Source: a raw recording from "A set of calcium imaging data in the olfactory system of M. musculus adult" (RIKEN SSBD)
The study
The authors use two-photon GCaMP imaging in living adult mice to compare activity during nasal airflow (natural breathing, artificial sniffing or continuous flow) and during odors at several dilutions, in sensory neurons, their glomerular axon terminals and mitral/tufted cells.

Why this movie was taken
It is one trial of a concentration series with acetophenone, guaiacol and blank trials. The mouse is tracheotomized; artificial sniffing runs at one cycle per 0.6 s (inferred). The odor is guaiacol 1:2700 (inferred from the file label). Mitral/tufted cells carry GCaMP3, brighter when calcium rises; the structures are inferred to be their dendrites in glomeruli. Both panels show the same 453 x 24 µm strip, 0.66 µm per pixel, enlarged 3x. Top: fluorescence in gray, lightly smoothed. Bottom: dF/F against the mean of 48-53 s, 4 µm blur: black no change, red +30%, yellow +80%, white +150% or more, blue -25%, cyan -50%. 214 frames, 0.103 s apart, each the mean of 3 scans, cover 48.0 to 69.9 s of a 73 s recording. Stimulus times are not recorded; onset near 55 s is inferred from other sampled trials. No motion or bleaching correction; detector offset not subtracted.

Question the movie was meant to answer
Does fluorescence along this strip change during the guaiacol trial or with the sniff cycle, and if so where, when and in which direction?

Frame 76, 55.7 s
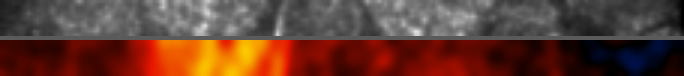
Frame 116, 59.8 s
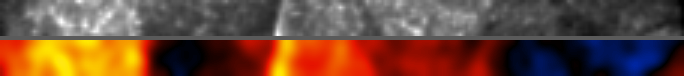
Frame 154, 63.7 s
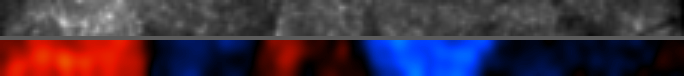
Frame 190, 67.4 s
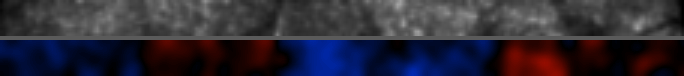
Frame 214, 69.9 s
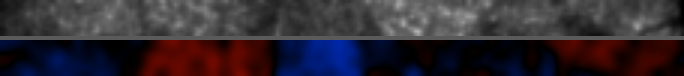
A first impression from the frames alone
Late synchronous surge near 61.3 s exceeds the odor-period response and fills in the sniff troughs. In the frames and kymograph, the near-end tufts pulse about once per 0.6 s with slowly declining peaks until about 61 s. From about 61.3 s they then hold their highest level (about 100%, against earlier peaks near 75-80%) for about 1 s with hardly any troughs. The intermediate tufts and brightest glomerulus jump at the same moment. Decay of calcium after odor offset predicts a fall, not a larger rise. The filled troughs suggest that the drive itself became briefly continuous: a valve or flow transient, a paused or longer sniff, a concentrated odor slug, or release from inhibition. GCaMP3 summation could also hide troughs. The notes report a rise at this time in acetophenone trials, so it is probably tied to the stimulus protocol.

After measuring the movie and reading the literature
Mouse glomerulus surges as the odor switches off
In one guaiacol trial, a cluster of nerve-cell branches in the mouse smell centre that was already excited by the odor brightened further for two sniffs, at about the time the odor probably ended; a smaller step appeared there in all four other trials opened, even the blank, and the cause is untested.

The decisive tests are missing: no valve, flow or odor record, no variation of odor duration, no imaging of sensory terminals in these trials, and no second guaiacol trial. Cause is therefore untested, and odor offset near 61.3 s is inferred.

What is seen is a real event. In the guaiacol trial the near-end glomerulus, its mitral/tufted dendrites already excited and pulsing with each sniff, slides to a peak of 1.03 and then makes two peaks of 1.71 and 1.68. The step of +0.62 compares with at most +0.05 at quiet times. Movement, saturation, scan averaging and global brightness do not explain it, since neighbours move in opposite directions.

The first description was too broad. Troughs are shallow, not absent, and the estimated drive remains two pulses. Two of the three named structures exceed their own odor-period peak; the intermediate glomerulus does not (1.06 against 1.17). The brightest gives one taller peak and then collapses.

The event follows the protocol. The near glomerulus steps up at this time in 5 of 5 trials, including the blank; the intermediate one in 4 of 4 odor trials and not in the blank. The far glomerulus in acetophenone 1:2700 and 1:8100, and the edge process in guaiacol, fall at the same time. However, the surge exceeds a strong odor response in only 1 of 2 trials: with acetophenone 1:100 it reaches 0.82 after 1.23.

I slightly prefer an offset response by lifting of suppression (45%) over a switching transient (40%). In acetophenone 1:2700 and 1:8100, sniff modulation of the near glomerulus shrinks during odor and then overshoots for seconds; in the blank it hardly changes. Several results speak against this. The blank shows a one-sniff step and an equally low mean beforehand; the blank's onset also drives the brightest glomerulus, so that line is not neutral. The intermediate mean is not below baseline late in the odor. The brightest glomerulus is strongly suppressed in 3 of 3 acetophenone trials and is not released. Suppression of the near glomerulus by guaiacol itself is never seen. Relief from receptor antagonism or adaptation also remains possible.

Offset responses in mitral/tufted glomeruli, with release of inhibition proposed, are in print (PMC13066794); so are responses to falling concentration (PMC6397952) and duration-tested OFF cells (PMC3578271). What is left as new is narrow: one glomerulus, in one mouse and one of two relevant trials, rising above its own strong odor response for two sniffs. The source paper could not be found, and may plot it.

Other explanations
1. Valve, flow or odor-slug transient at switch-off (about 40%). FOR: blank step in the near glomerulus (+0.13 v null 0.09), and the blank also drives the brightest glomerulus at onset (to 0.73), so the blank line carries a trace of odor or a flow change. AGAINST: blank step is small and lasts one sniff; acetophenone 1:2700 and 1:8100 changes last seconds; intermediate has no blank step; edge and far structures fall. It probably contributes to the guaiacol surge, in an unmeasured share.
2. Relief of receptor antagonism or adaptation in sensory neurons as concentration falls (about 12%). Not separable here.
3. Paused or longer sniff (under 2%). AGAINST: the far glomerulus in the same trial keeps its 0.60 s rhythm, drifting about 0.06 cycle; its modulation does dip (0.14 to 0.07).
4. GCaMP3 summation alone: explains shallow troughs, not larger peaks.
5. Artefact of motion, focus, saturation or data reduction (about 1%). Registration moves by at most about 0.25 of a 2-um reduced pixel; at most 3% of pixels are near saturation, which would lower peaks; neighbours move in opposite directions. Averaging three scans (0.103 s per frame, about six per sniff) can blunt peaks and troughs but cannot create a two-sniff rise. The single optical plane cannot exclude small axial shifts, but these would not give opposite signs at sharp glomerular borders.

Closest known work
NEAREST: PMC13066794 (opened, passages read). Mitral/tufted dendrites in glomeruli of awake mice, 5 s odors including acetophenone; OFF responses anticorrelated with ON, rebound after suppression, release of inhibition proposed. Same: compartment, rise of suppressed and fall of excited glomeruli at offset. Differs: awake, GCaMP6f, trial-averaged, not sniff-resolved. Left as new: a glomerulus already strongly excited going higher for two sniffs at the switch (1 of 2 such trials).
PMC6397952 (opened, passages read): some mitral/tufted cells respond to a concentration drop; spike recordings, concentration steps.
PMC3578271 (opened, passages read): OFF responses of juxtaglomerular neurons whose latency follows odor duration, the test missing here; other cells.
PMC8059884 (opened, passages read): varied glutamate input to mitral/tufted dendrites, including slow decay after offset; no offset surge in the passages read.
PMC7335155 (abstract only): antagonism in sensory neurons; bears on rival 2.

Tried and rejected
Continuous drive: not supported, two pulses remain. Sniff pause: rejected. Motion, focus, saturation: rejected. Guaiacol-specific event: rejected, near step in 5 of 5 trials. Absent from blank: rejected. All three structures exceeding their odor-period peak: rejected, 2 of 3. Surge exceeding the response whenever this glomerulus is excited: rejected, 1 of 2. General release of all suppressed glomeruli: rejected, the brightest stays suppressed in 3 of 3 acetophenone trials. Absolute brightness across trials: abandoned, as baselines differ unequally between structures and per-movie contrast is unknown; so the blank's share of the surge is not given as a fraction. Also noted: the near glomerulus had weaker sniff modulation before guaiacol (0.08) than in the other trials (0.20-0.23), so its starting state differed.

